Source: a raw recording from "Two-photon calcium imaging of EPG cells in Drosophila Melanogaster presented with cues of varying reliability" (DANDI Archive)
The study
The authors image EPG neurons, the head-direction (compass) cells of the Drosophila central complex, in head-fixed flies walking on an air-supported ball, and ask how the reliability of cues shapes the head-direction signal and how cues are combined and learned.

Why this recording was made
It is one of many, not chosen for what it shows. An adult female (fly 64, 60D05/GCaMP7f) sees a bright stripe rotating in open loop, independent of her turns; its speed, direction and position are not in the file. GCaMP7f brightens with calcium, a proxy for activity. The protocerebral bridge runs across the frame; each half maps the full circle of directions. Top: fluorescence. Bottom: rise above each pixel's 20th percentile in the clip, where leftover brain movement also shows. Two-photon volumes, mean of 12 planes (depth is lost), two volumes averaged per frame, about 0.22 s apart, 0 to 29.88 s. Smoothed, motion-corrected in plane, fixed contrast; rotated, possibly mirrored. No scale. Ball heading, sampled every 1 s, stays between -16 and 36 degrees until 25 s, then reaches 94 at 27 s, the last value given.

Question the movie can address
How is EPG activity distributed along the bridge, and does it change over time while the stripe rotates and the fly turns or stays still?

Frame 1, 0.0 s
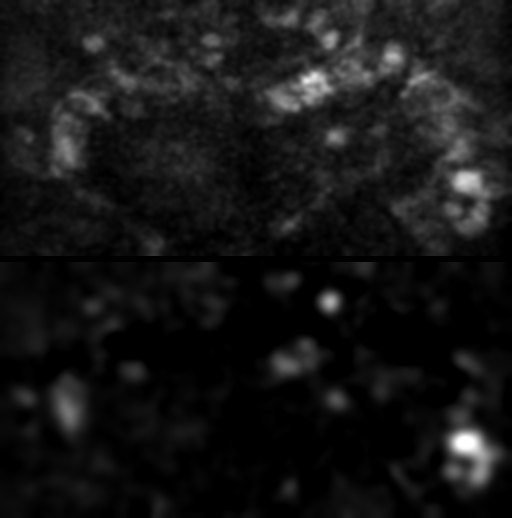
The protocerebral bridge is the site where EPG compass neurons send their axons. Each EPG cell takes input in one wedge of the ellipsoid body ring and projects to one glomerulus in one half of the bridge. Known work shows that recurrent excitation and broad inhibition keep a single activity bump on the ring, which appears in the bridge as two copies, one per half. Turning signals shift the bump, and visual inputs through plastic inhibitory ring-neuron synapses anchor it. Here the stripe rotates independently of her turns, so the experiment asks whether the bump follows the visual cue, her own movement, neither or a compromise.

At the start, EPG activity on the arch is weak and confined to two places: the inner end of one half and the outer end of the other. These fit the two copies of one bump, because the inner end of one half and the outer end of the other receive from neighbouring parts of the ring. The brightest signal is a cluster of round spots beyond the tip of the arch; with a few others off the arch they are probably EPG cell bodies, not glomeruli, brought in by the depth sampled, since depth is collapsed. A single frame cannot show what the bump is following.

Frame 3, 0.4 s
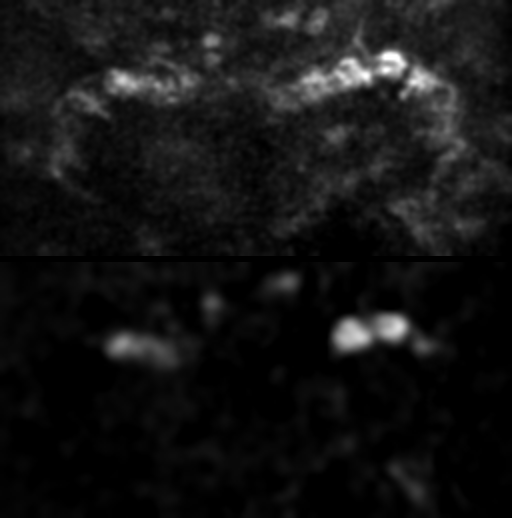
The EPG network now shows a single bump as two copies. In one half, two neighbouring glomeruli midway along the arch carry most of the GCaMP7f signal; in the other half, a weaker patch lies in the middle-to-inner stretch. Both copies are already there at 0.2 s, beside a last trace at the innermost glomeruli, and by 0.4 s they have strengthened while that trace is gone. Signal then also reaches outward in the brighter half and inward in the weaker one, the same direction along the arch, as expected if the bump is starting to shift on the ring. One frame step is too little to be sure.

The round spots off the arch, probably cell bodies, vanished within 0.2 s, faster than GCaMP7f usually decays (half-decay about 0.28 s in other fly neurons, PMC10060165). Related recordings begin with a similar image jump, so the first volumes probably sampled a different depth. The faint matched pair on the arch at 0.0 s could still be the bump's real previous position, but a depth jump mixed in makes that handover uncertain. Whether the stripe or her own movement drives the bump cannot be judged yet.

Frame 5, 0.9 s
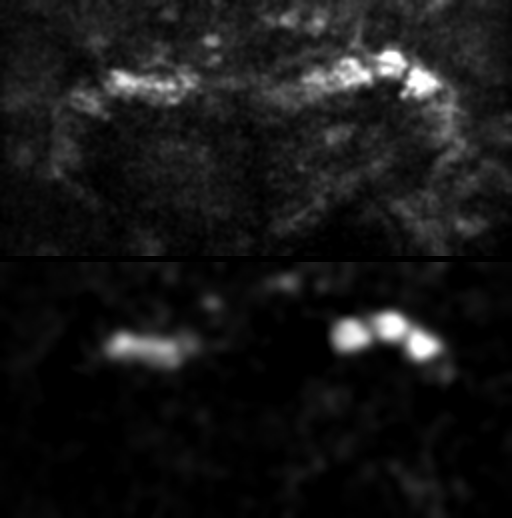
The EPG bump is extending along the ring, supporting the earlier hint of a shift. In the brighter half, the next glomerulus outward goes from weak at 0.4 s to among the brightest by 0.7 s and stays high, with a trace of signal beyond it by 0.9 s. In the other half, activity strengthens and spreads inward, the matching direction along the arch, so both copies seem to change together, as a shared ring input would produce.

The trailing side has not clearly let go: the innermost active glomerulus dips at 0.7 s but recovers by 0.9 s, so the bump has widened more than moved. GCaMP7f rises faster than it decays, so lingering calcium could broaden a moving bump, but the recovery suggests continued firing or residual brain motion. Probably turning signals or the rotating stripe recruit the leading EPG cells; without stripe position or finer ball data, the movie cannot say which.

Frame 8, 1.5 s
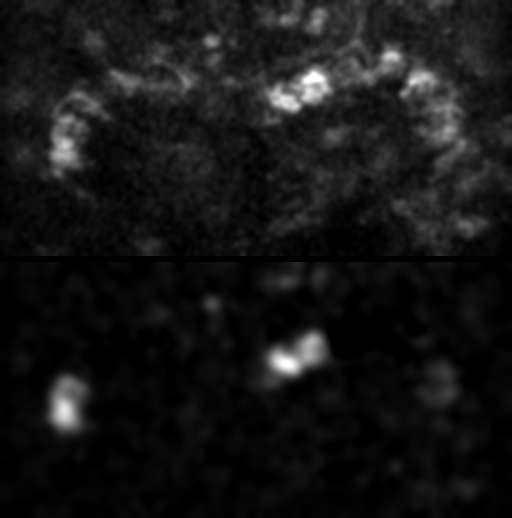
The EPG bump now travels past the edge of the bridge map and re-enters at the other end of each half, as expected when activity moves around a closed ring. In the previously brighter half, activity advances outward through 1.1 s, then the innermost glomerulus lights up at 1.3 s and its outer neighbour joins by 1.5 s. The other half hands over from its middle-to-inner stretch to its outer end at the same time.

The trailing glomeruli do let go, so the earlier widening was probably the start of a real shift. The bump covers roughly half the map in about 0.6 s. Sampled ball heading spans only 52 degrees up to 25 s, so a sustained turn is an unlikely sole cause; stripe input or internal drift are possible. Old and new sites briefly coexist, so a final jump is also possible. Old sites fade unusually fast for GCaMP7f; a depth shift may contribute, but hardly explains matched gains in both halves.

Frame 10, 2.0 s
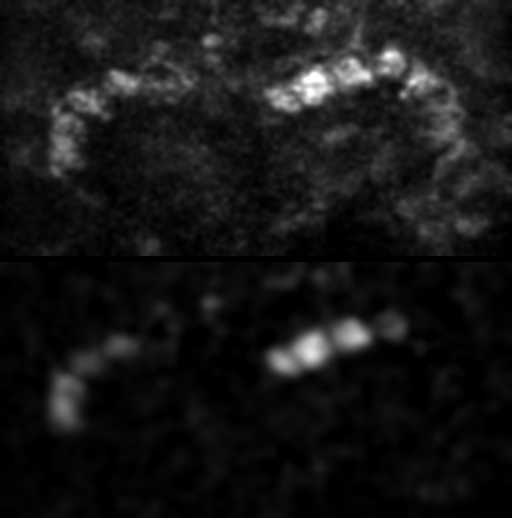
The EPG bump pauses briefly and then moves on around the ring in its earlier direction. Through 1.7 s it holds its place while the second-innermost glomerulus of the brighter half strengthens and the last signal at that half's outer stretch fades, completing the hand-over. By 2.0 s the next glomerulus outward is strongly active and the one beyond it weakly so, as the innermost dims. In the other half, the outer end weakens and two more inward glomeruli join.

These matched steps through neighbouring glomeruli favour a travelling bump over isolated jumps. The bump's centre moves only about one glomerulus, but activity now spans about four per half, probably because lingering calcium and volume averaging broaden a moving bump.

The leading edge is nearing the mid-arch site active at 0.4 s, so the bump may have gone most of the way around. The ball's sampled heading hardly fits that, leaving stripe drive or internal drift.

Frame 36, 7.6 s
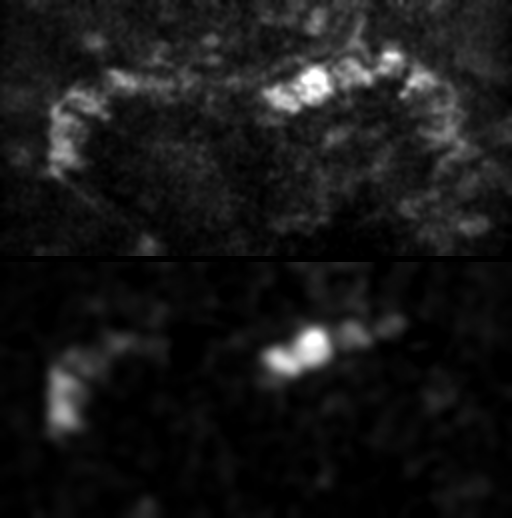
The EPG network has gone through three full rounds since 2.0 s and is back at nearly the same map position with a tighter bump: the innermost two glomeruli of the brighter half dominate, with the outer end of the other half as their counterpart. It alternates between two sites. Mid-arch glomeruli, matched by the other half's inner stretch, hold activity at 2.2–3.1, 3.9–4.8 and 5.9–6.8 s; the inner pair holds it at 3.3–3.7, 5.0–5.7 and 7.0–7.6 s. Within stays activity creeps outward: the fifth glomerulus grows during each mid-arch stay, and the peak passes from the innermost glomerulus to the second during each inner stay. By 7.6 s weak mid-arch signal reappears, so the next departure may be starting.

Both halves switch together, arguing against depth motion. The return could be a fast lap through the outer glomeruli, where only faint signal appears at 3.3 and 7.0 s, or a direct step back; my earlier steady-travel reading is therefore less secure. A roughly 1.9 s recurrence does not fit ball headings sampled each second within 52 degrees. Rotating-stripe input through ring neurons is a plausible driver, with the uneven dwell perhaps reflecting preferred anchoring sites.

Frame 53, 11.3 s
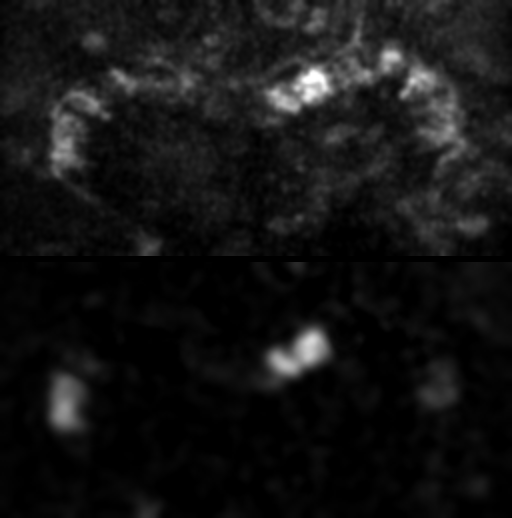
The EPG network still alternates between the same two map positions. At 11.3 s the bump is back where it was at 7.6 and 9.4 s, on the innermost two glomeruli of the brighter half and the outer end of the other. The roughly 1.9 s recurrence has persisted, which favours a periodic drive, plausibly the rotating stripe, over random wandering; without the stripe's period this cannot be tested.

What changes is the route and strength. The first return runs outward: the fifth glomerulus peaks at 8.3–8.5 s, the two outermost rise at 8.7 s, and the innermost leads its neighbour by 8.9 s, though the inner pair was already rising at 8.5 s. That supports a forward lap around the ring. The next return is less clean: at 10.5 s the bump is dimmer and spread both outward and inward, with the second glomerulus rising before the innermost, which leads only at 10.9 s, so a fading bump may coexist with a rebuilding one, blurred by volume averaging. The mid-arch stay at 9.8–10.5 s is also weaker than earlier ones, while the outermost glomeruli now stay weakly active between visits. From 8 to 11 s her sampled heading changes by only about 4 degrees, so the weakening comes as she stops turning. By 10.9 s mid-arch is silent again, probably because broad inhibition restores one winner.

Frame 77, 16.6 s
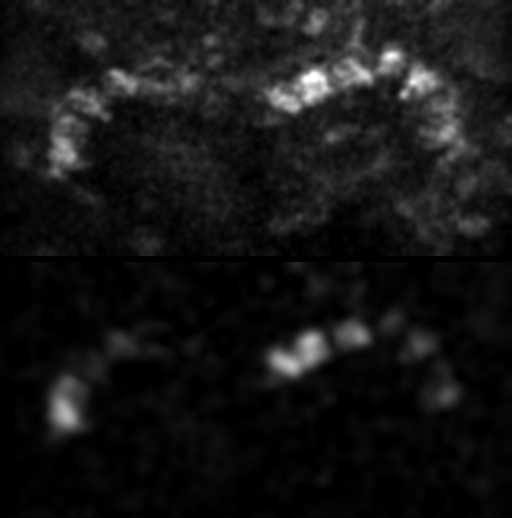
The EPG network keeps its roughly 1.9 s cycle, but the bump weakens, shifts outward and then recovers. Summed over a cycle, GCaMP7f along the bridge falls by about a fifth between 11 and 13 s and is fully back by 16 s. In the weak cycles the mid-arch stay is brief: at 12.0 s the fifth glomerulus leads, at 12.2–12.6 s the two outermost are as active as the innermost or more so, and by 12.9 s the innermost leads alone. That sequence, repeated more dimly at 14.0–14.6 s, is a forward lap across the map's edge. Volume averaging alone would not lower the signal across whole cycles.

Her sampled heading stays at 19–20 degrees from 11 to 14 s, then changes again by 16 s, so weak activity goes with not turning. In other work EPG bump amplitude also rises with rotational speed (PMC5440168, PMC9729112). Her rhythm does not stop when she does, which favours a periodic visual anchor over self-motion; without stripe position neither that nor learning can be tested.

From 14.6 s the bump strengthens. Its peak creeps outward within each stay, from the innermost glomerulus to the second over 14.6–15.0 s, then toward the fifth over 15.7–15.9 s. Hand-overs at 15.3 and 16.4 s pass through a broad state in which old and new sites share activity in both halves, so a fast forward lap or a replacement both remain possible there.

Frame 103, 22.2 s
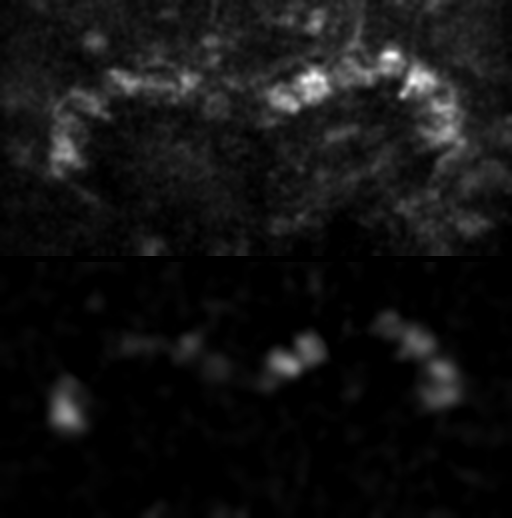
The EPG network is still cycling through the bridge every 1.9 s or so: 22.2 s nearly reproduces 20.3 s. The rhythm has not drifted since 16.6 s, so a periodic drive such as the stripe remains the plausible pacemaker. The mid-arch stay, however, sits about half a glomerulus further outward from 19 s on than at 17 s, in both halves.

The hand-overs near 18.3, 20.3 and 22.2 s all favour a forward lap. In the last one, in the brighter half, the peak moves from the fourth to the fifth glomerulus over 21.4–21.8 s, then signal reaches the outermost ones by 22.0 s, before the inner pair takes the lead at 22.2 s. The other half's trailing signal shifts inward as its outer end takes over. The third glomerulus is nearly silent at 22.2 s, so my step-back reading looks unlikely for these cycles; activity probably wraps around the ring.

Travel remains uneven. GCaMP7f is strongest mid-arch and dim and broad at 20.9 and 22.2 s. Fast movement blurred by averaging could explain this, as could weakened activity between two preferred anchoring sites. The cycle as a whole is also dimming slightly by 22 s, again as her heading settles, at 23–29 degrees from 19 s.

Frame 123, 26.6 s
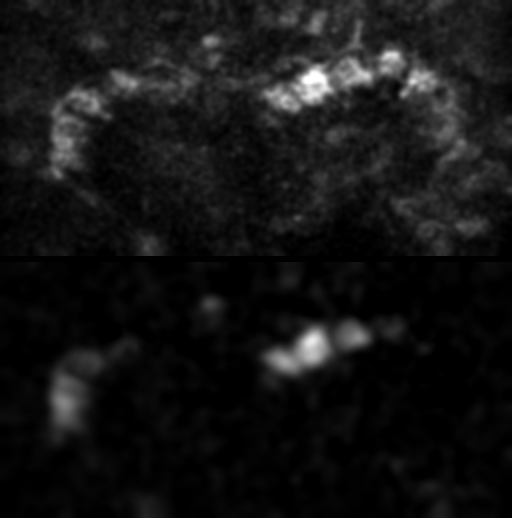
The EPG network keeps its roughly 1.9 s cycle through a still period and then a turn, and its return path changes between them. While her sampled heading holds at 29 degrees (22–25 s), the bump is dim, and it again laps forward: the fifth glomerulus leads at 23.8 s, the outermost are active at 23.8–24.0 s and the innermost leads by 24.2 s.

The next return looks like a retrace. In the brighter half, the peak moves from the second glomerulus at 24.6 s to the third and then the fifth by 25.3 s. By 25.7 s the third leads again, and a dim, broad state at 26.0 s links it to the inner pair, which is strongest at 26.4 s. Outer glomeruli are only weakly active during this return, and the other half's signal bridges back toward its outer end. A very fast lap could still be missed.

Her heading changes by 65 degrees between 25 and 27 s, so a turning signal may contribute to this reversal, but similar ambiguous returns occurred without such turns. As she starts to turn the inner pair also becomes brighter than in the two cycles before. At 26.6 s the third glomerulus joins the inner pair again, on the usual schedule, so visual input plausibly still sets the timing.

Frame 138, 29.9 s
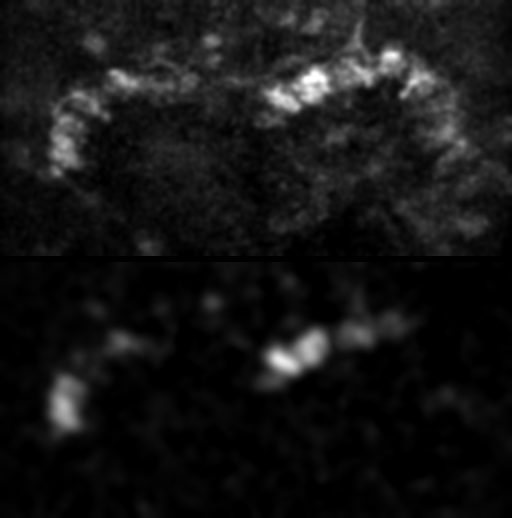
The EPG network completes another roughly 1.9 s cycle, but after the late turn its mid-arch stay has moved. In the brighter half, the peak shifts from the innermost to the second glomerulus over 28.1–28.4 s, reaches the third and fourth by 28.8 s and includes the fifth by 29.2 s, with the other half's counterpart moving inward. At 27.0–27.5 and 28.8–29.4 s the third and fourth glomeruli dominate and the fifth is weaker, whereas before the turn the fifth often led. The other half's patch has shifted toward its outer end to match. Both copies have thus moved back along the travel direction by about one glomerulus, and they are brighter.

A 65-degree turn could shift the bump by about that much if self-motion contributed, but the same narrow mid-arch stay occurred early in the movie with her heading near its start, so a change in turning state or gain may explain it instead. Heading is unknown after 27 s. The unbroken rhythm keeps visual drive plausible.

The return is again abrupt. At 29.7 s the inner pair rises while the third and fourth still lead, and the innermost wins by 29.9 s. The outer glomeruli show no sequential activation then, so backtracking or direct replacement fits better than a forward lap. Volume averaging could blend the two sites and hide a fast lap. Without stripe position the pattern cannot reveal learning.

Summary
EPG neurons carry the fly's compass. Known recurrent excitation and broad inhibition keep one activity bump on the ellipsoid body ring, and each half of the bridge receives a copy. By 0.4 s GCaMP7f shows these copies; the 0.0 s image is mixed with a depth jump. The bump then cycles between two map positions. One is the innermost pair of glomeruli in the brighter half, matched by the other half's outer end (1.5, 7.6, 29.9 s). The other is mid-arch, matched by the other half's inner stretch.

The mid-arch glomeruli pulse 16 times, about 1.90 s apart. The timing is steady, but amplitude and route are not. Around 10–14 s and 22–26 s, mid-arch pulses weaken and the outermost glomeruli join, giving forward laps (12.0–12.9, 22.0–22.5, 23.8–24.2 s). At 3–7 and 26–30 s, mid-arch pulses are strong, the outer glomeruli stay faint or silent, and the return looks like backtracking or replacement. Rotating-stripe input is the plausible pacemaker: recordings from this and two other flies, turning very differently, share a 3.8–3.9 s rhythm, twice this period, as preset stripe speeds would give.

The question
The movie answers the descriptive question clearly for distribution and time course. EPG activity usually occupies a few neighbouring glomeruli per half and changes in both halves together (1.5 and 7.6 s), with broad transitional states (22.2 s). It cycles every 1.90 s while sampled headings span only 52 degrees until 25 s, and the rhythm continues when she does not turn (11–14 and 22–25 s), so turning is an unlikely pacemaker. Turning versus staying still does go with a difference in strength: cycle-averaged signal falls by about 40% from 6 s to 13–14 s and again to 24–25 s, both times when heading is constant, and recovers when turning resumes. After the 65-degree turn the rhythm holds, but the mid-arch stay sits about one glomerulus further back. With heading sampled once a second and stripe position unknown, the movie cannot establish the cause, nor show cue learning.

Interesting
1. Bump strength waxes and wanes with her turning while the rhythm persists. In other work EPG bump amplitude rises with rotational speed (PMC5440168, PMC9729112), and self-motion input, arousal or dopamine could set this gain. It is not bleaching, because the signal recovers, nor visible loss of focus. Confidence is moderate: there are two still periods, some related recordings show the link and others do not, and forward walking is unknown. Many still and moving bouts at one stripe speed would test it.

2. The bump lingers at two sites and crosses the rest quickly or dimly. Uneven ring-neuron synapses could create preferred anchoring sites, but an unseen part of the stripe's path or uneven labelling could also do so. Confidence is moderate. Plotting bump against stripe position in both rotation directions, then rotating the arena, would test it.

3. Returns differ with behaviour: forward laps mostly when she is still (12.4, 24.0 s), backtracking or replacement mostly around turning (7.0, 26.0 s). Self-motion signals that contradict the stripe might hold the bump back until it slips. There are exceptions (1.3, 18.3 s), and confidence is low because averaging blurs transitions. Imaging the ring itself faster, across stripe speeds, would reveal the path.

